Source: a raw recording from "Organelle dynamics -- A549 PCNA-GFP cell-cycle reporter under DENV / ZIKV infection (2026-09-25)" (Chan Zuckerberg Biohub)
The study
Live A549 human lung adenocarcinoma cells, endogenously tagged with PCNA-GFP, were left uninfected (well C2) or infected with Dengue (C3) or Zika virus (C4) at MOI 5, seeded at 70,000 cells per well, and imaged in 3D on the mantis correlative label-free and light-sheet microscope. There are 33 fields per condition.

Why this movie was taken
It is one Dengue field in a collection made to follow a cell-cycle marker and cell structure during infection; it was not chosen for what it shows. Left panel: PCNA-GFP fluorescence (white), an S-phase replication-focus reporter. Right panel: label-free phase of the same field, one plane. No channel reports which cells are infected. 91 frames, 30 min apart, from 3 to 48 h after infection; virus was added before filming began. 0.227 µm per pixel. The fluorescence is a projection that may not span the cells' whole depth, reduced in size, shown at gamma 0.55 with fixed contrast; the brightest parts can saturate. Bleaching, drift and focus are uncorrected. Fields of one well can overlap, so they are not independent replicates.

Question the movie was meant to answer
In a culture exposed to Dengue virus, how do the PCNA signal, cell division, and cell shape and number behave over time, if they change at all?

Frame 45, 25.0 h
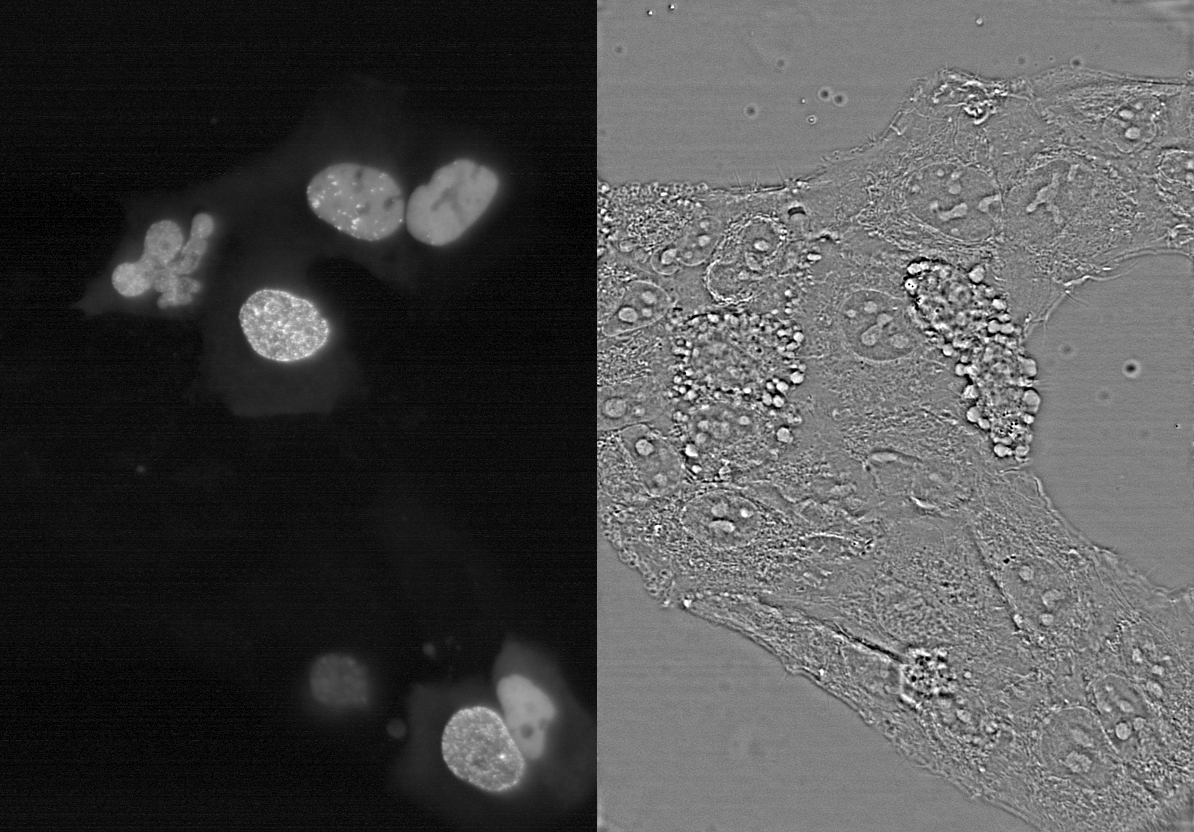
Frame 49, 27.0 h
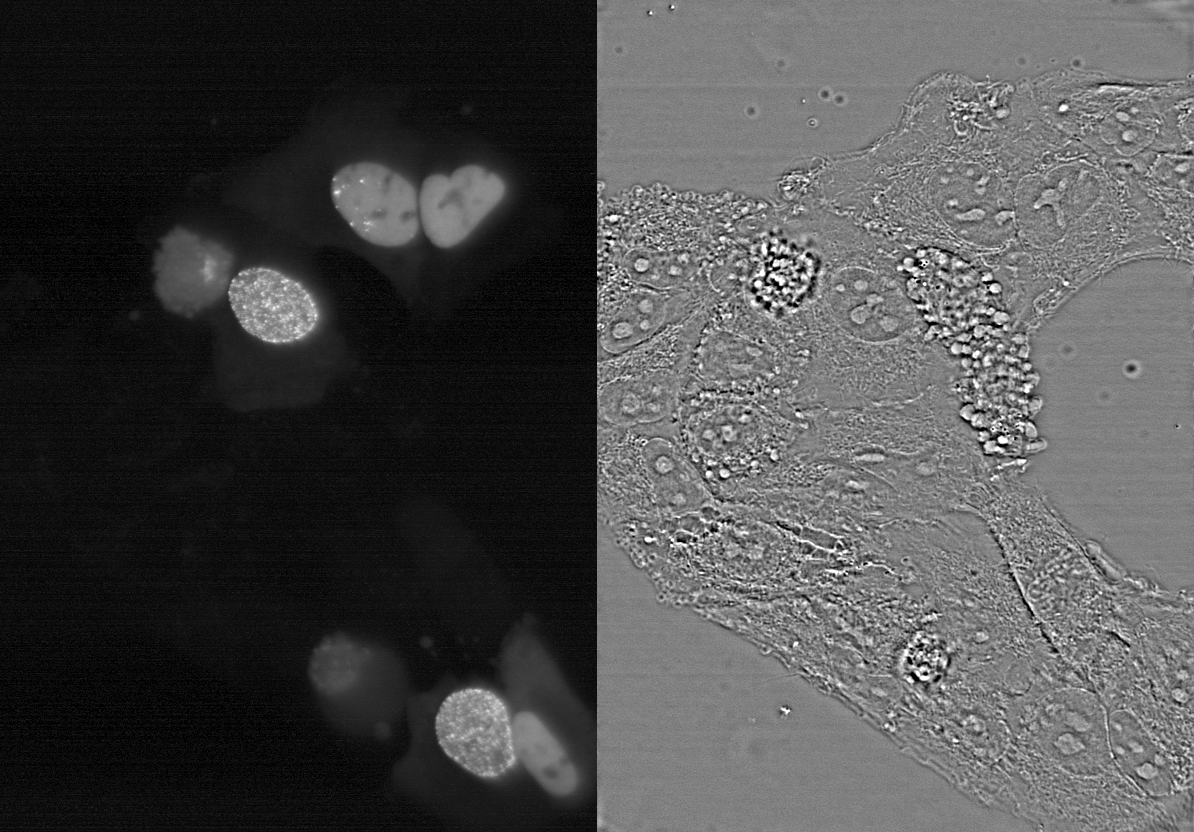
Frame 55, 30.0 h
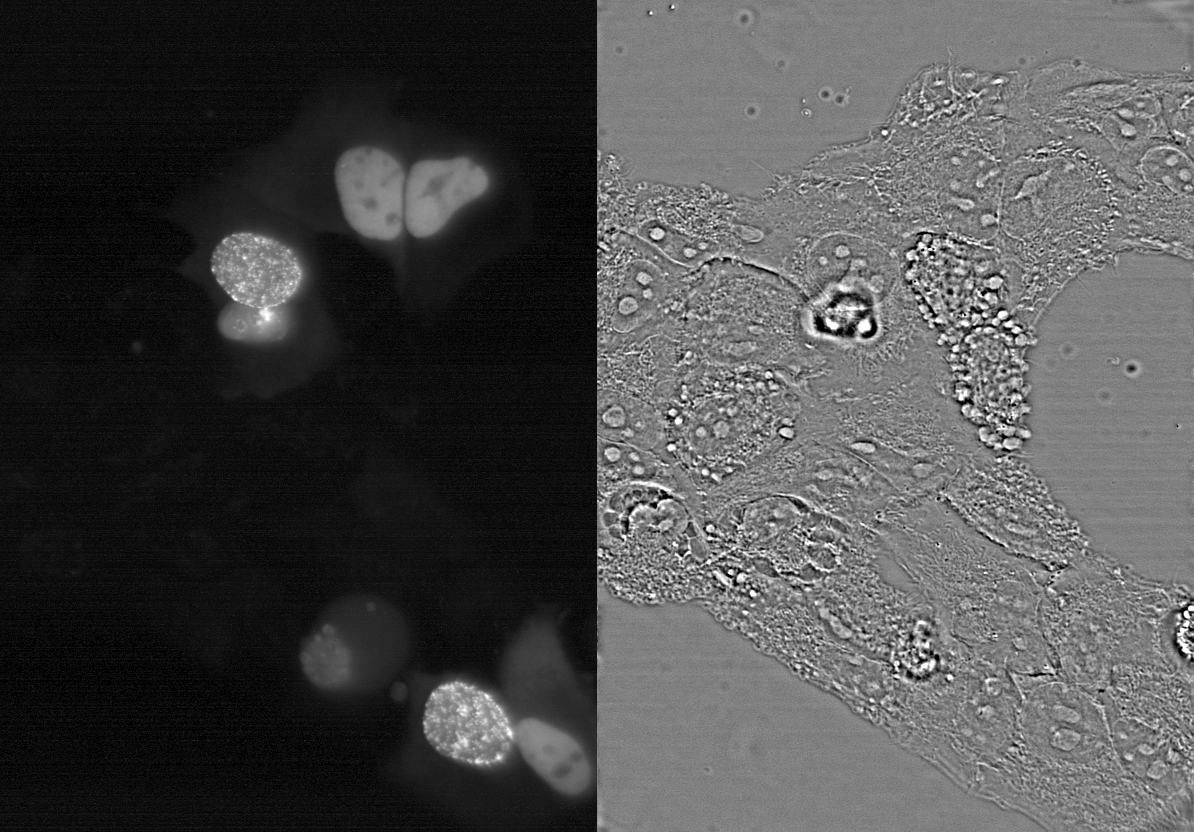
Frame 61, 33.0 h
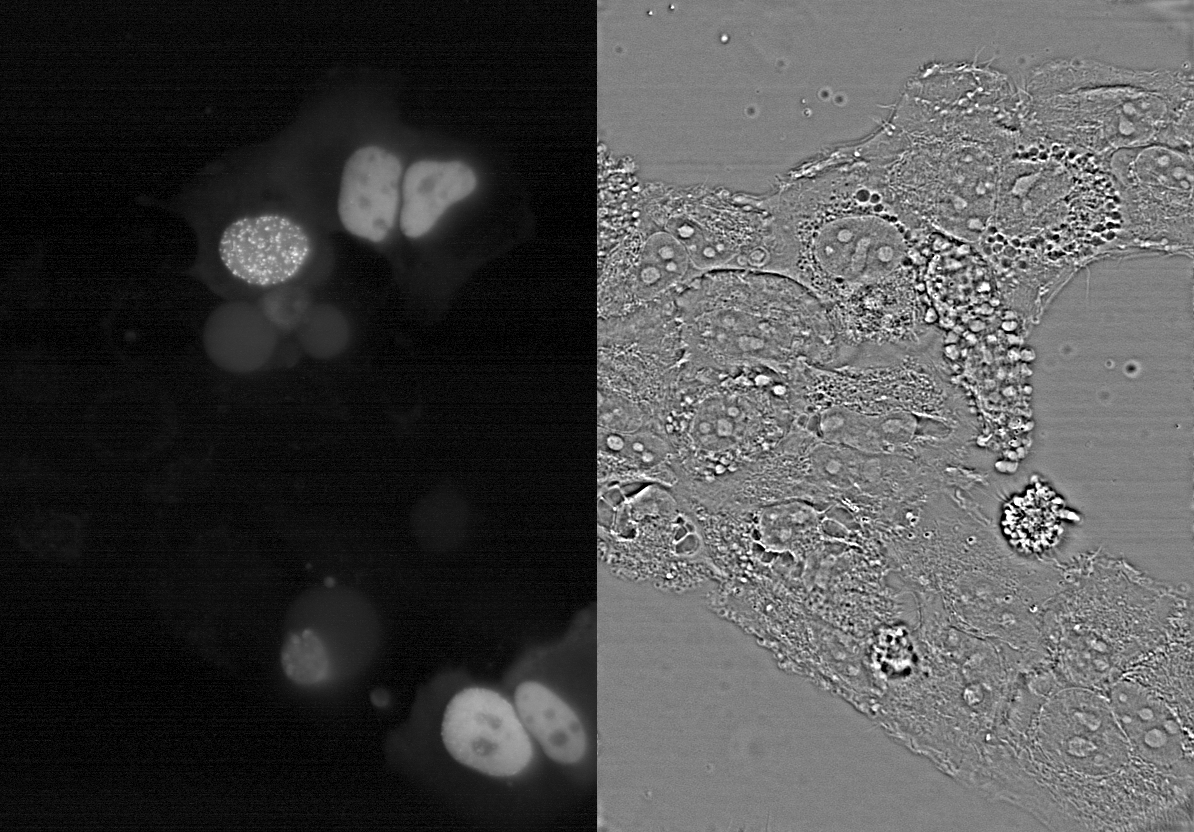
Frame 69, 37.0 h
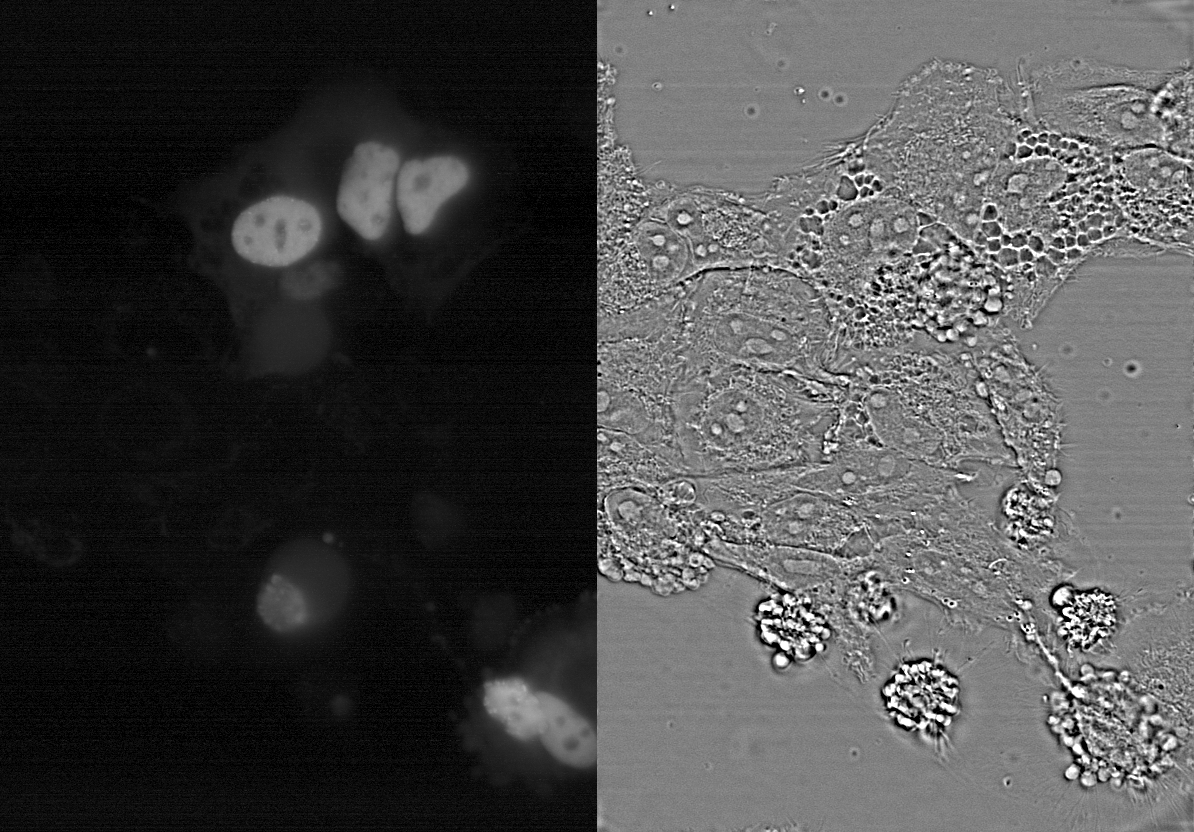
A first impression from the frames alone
Dead-cell balloons keep PCNA-GFP for many hours instead of bursting and emptying. Seen: the lower corpse loses phase contrast and much signal by 25.0 h, yet a balloon with dilute PCNA stays beside a denser remnant through 48 h. Other balloons grow smooth and also hold signal. Inference: the bounding membrane still retains a large protein while admitting water, so ballooning here may be sealed osmotic swelling, not complete lysis. In other cell types NINJ1 drives final plasma-membrane rupture, and its loss leaves ballooned corpses; reduced rupture is one speculative explanation. This qualifies the notes' secondary-necrosis reading.

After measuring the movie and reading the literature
Some dead-cell balloons hold protein for hours
In dengue- and Zika-exposed lung cancer cell cultures, four of the five dead-cell balloons measured still showed PCNA-GFP 8 hours or more after forming, but only two were still filled when filming ended, and two of the five lost half or more of their estimated signal.

What is missing comes first. No dye, LDH assay, infection marker or NINJ1 perturbation exists here, and the control frames viewed held no clear tagged death. Permeability, virus dependence and mechanism are untested.

Some tagged cells in this dengue-exposed field die by rounding and blebbing, then extrude a smooth balloon beside a granular remnant. I measured five balloons, chosen by eye: three here and two in a Zika field. Four of five showed PCNA-GFP for at least 8 h; two of five, A and C, were still filled at film end. A was filled from 25.5 to 48 h (net 33 and 40 units).

The signal is unlikely to be autofluorescence: a large phase-visible balloon on one untagged corpse matched its surroundings. Fading phase contrast does not mean emptying: C's outline fades while its disc stays filled.

Growth gives the best leakage test. In two hours C's radius rose from 36.5 to 55.9 pixels and its signal fell from 119 to 43; signal times radius squared fell 15%, times radius cubed rose 31%. Most dimming is thus dilution. The right Zika balloon kept signal times radius squared at 24-34 for 8 h, then fell to about 9 as its outline collapsed, so emptying is visible when it happens. By inference, with an assumed diffusion constant, a steadily open protein-sized pore would empty such balloons in about an hour.

Other measurements go against general retention. The left Zika balloon fell from 111 to 60 in two hours and to 34 by 31.5 h. B's large balloon fell from 72 to 26, later shrank and brightened, possibly inside a neighbour, and was gone from view by 44 h; a smaller one vanished after 34.5 h. C fades with an apparent 9.7 h time constant. Corpse totals fell around swelling in C, A and Zika left.

The archive's projection matters. Its type and depth are unknown, and A's total rebounds from 254 to as much as 470, so apparent losses or gains of nearly twofold can be artefact. It could distort amounts; it is unlikely to create sharp filled discs.

Filled balloons recur in two of three other virus-exposed movies; one dengue field has mostly compact corpses.

Nearest known: macrophages lacking NINJ1 keep ferroptotic balloons that wild type loses by 5 h (PMC10987646); virus-triggered ballooning secondary necrosis is also known. What remains new is a duration for PCNA-GFP retention in a few balloons. The record reports nothing on it.

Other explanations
1. Leaky balloon refilled from the remnant: about 0.15. For: the remnant is always denser, and remnants were not integrated separately. Against: corpse A's total is roughly flat for 22 h.
2. Protein bound or gelled, so pores would not empty it: about 0.10. For: granular remnant. Against: smooth balloons that dilute as they grow.
3. Engulfment by a neighbour preserving or compressing the balloon: about 0.10 overall. Plausible for B (inside a live tagged cell's footprint) and Zika left after about 32 h; A lies over other cells and is not excluded; unlikely for C and Zika right, over open substrate.
4. Autofluorescence, glow or projection alone: about 0.05. Against: untagged balloon at background (n = 1), sharp disc edges, phase outline matching the disc in C and Zika right.
Separate, not exclusive: reduced NINJ1-driven rupture as the cause of retention. Untested, about 0.1.

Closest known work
Nearest, PMC10987646 (opened, passages): wild-type and Ninj1-/- macrophages in ferroptosis both balloon; wild type loses the balloons by 5 h, knockouts keep them then. Same: persistent balloons read as unruptured membrane. Differs: macrophages, chemical ferroptosis, genetic test. Left as new here: only the hours-long persistence of an endogenous PCNA-GFP signal in a few balloons of flavivirus-exposed A549 cultures.
PMC9754625 (opened, passages): glycine or NINJ1 loss keeps ballooned macrophages with suppressed LDH release.
PMC5216131 (opened, passages): DFNA5/GSDME drives ballooning secondary necrosis with LDH release, also after VSV infection; reports release, not retention.
PMC8720079 (opened, abstract and passages): GSDME and size-dependent dextran influx and efflux in secondary necrosis of L929 cells.
PMC12401683 (opened, passages): NINJ1 and apoptotic-body stability, about 3-6 h in culture.
PMC10657445 (opened, passages): swelling triggers NINJ1 oligomerisation; permeabilisation needs a further step.
PMC5752838 (opened, passages): review of membrane changes in cell death.
PMC13631255 (opened, search words gave no match; abstract only): membrane repair delays secondary necrosis.
PMC12454662 (not opened, abstract): NINJ1-mediated lysis in influenza-infected macrophages.

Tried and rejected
Whole-corpse signal as proof of conserved mass: rejected, since A rebounds after 25.0 h. B's late shrinking and brightening as sealed water loss: set aside, since it lies inside a live cell's footprint and net x r^2 more than doubles from its minimum. Bleaching reference: a live tagged pair drops from 3267 to 2267 (25-35 h) then is roughly stable, confounded by the cell cycle; no correction made. Late circle fits to C (residuals up to about 10 px) are not used for the dilution test. Comparison with uninfected wells: no tagged deaths seen there. A full census of corpses and a separate remnant integration were not done. Some pre-balloon frames saturate (Zika left 23.5-24.0 h, and nearly C at 38.0 h), so their losses may be underestimated.

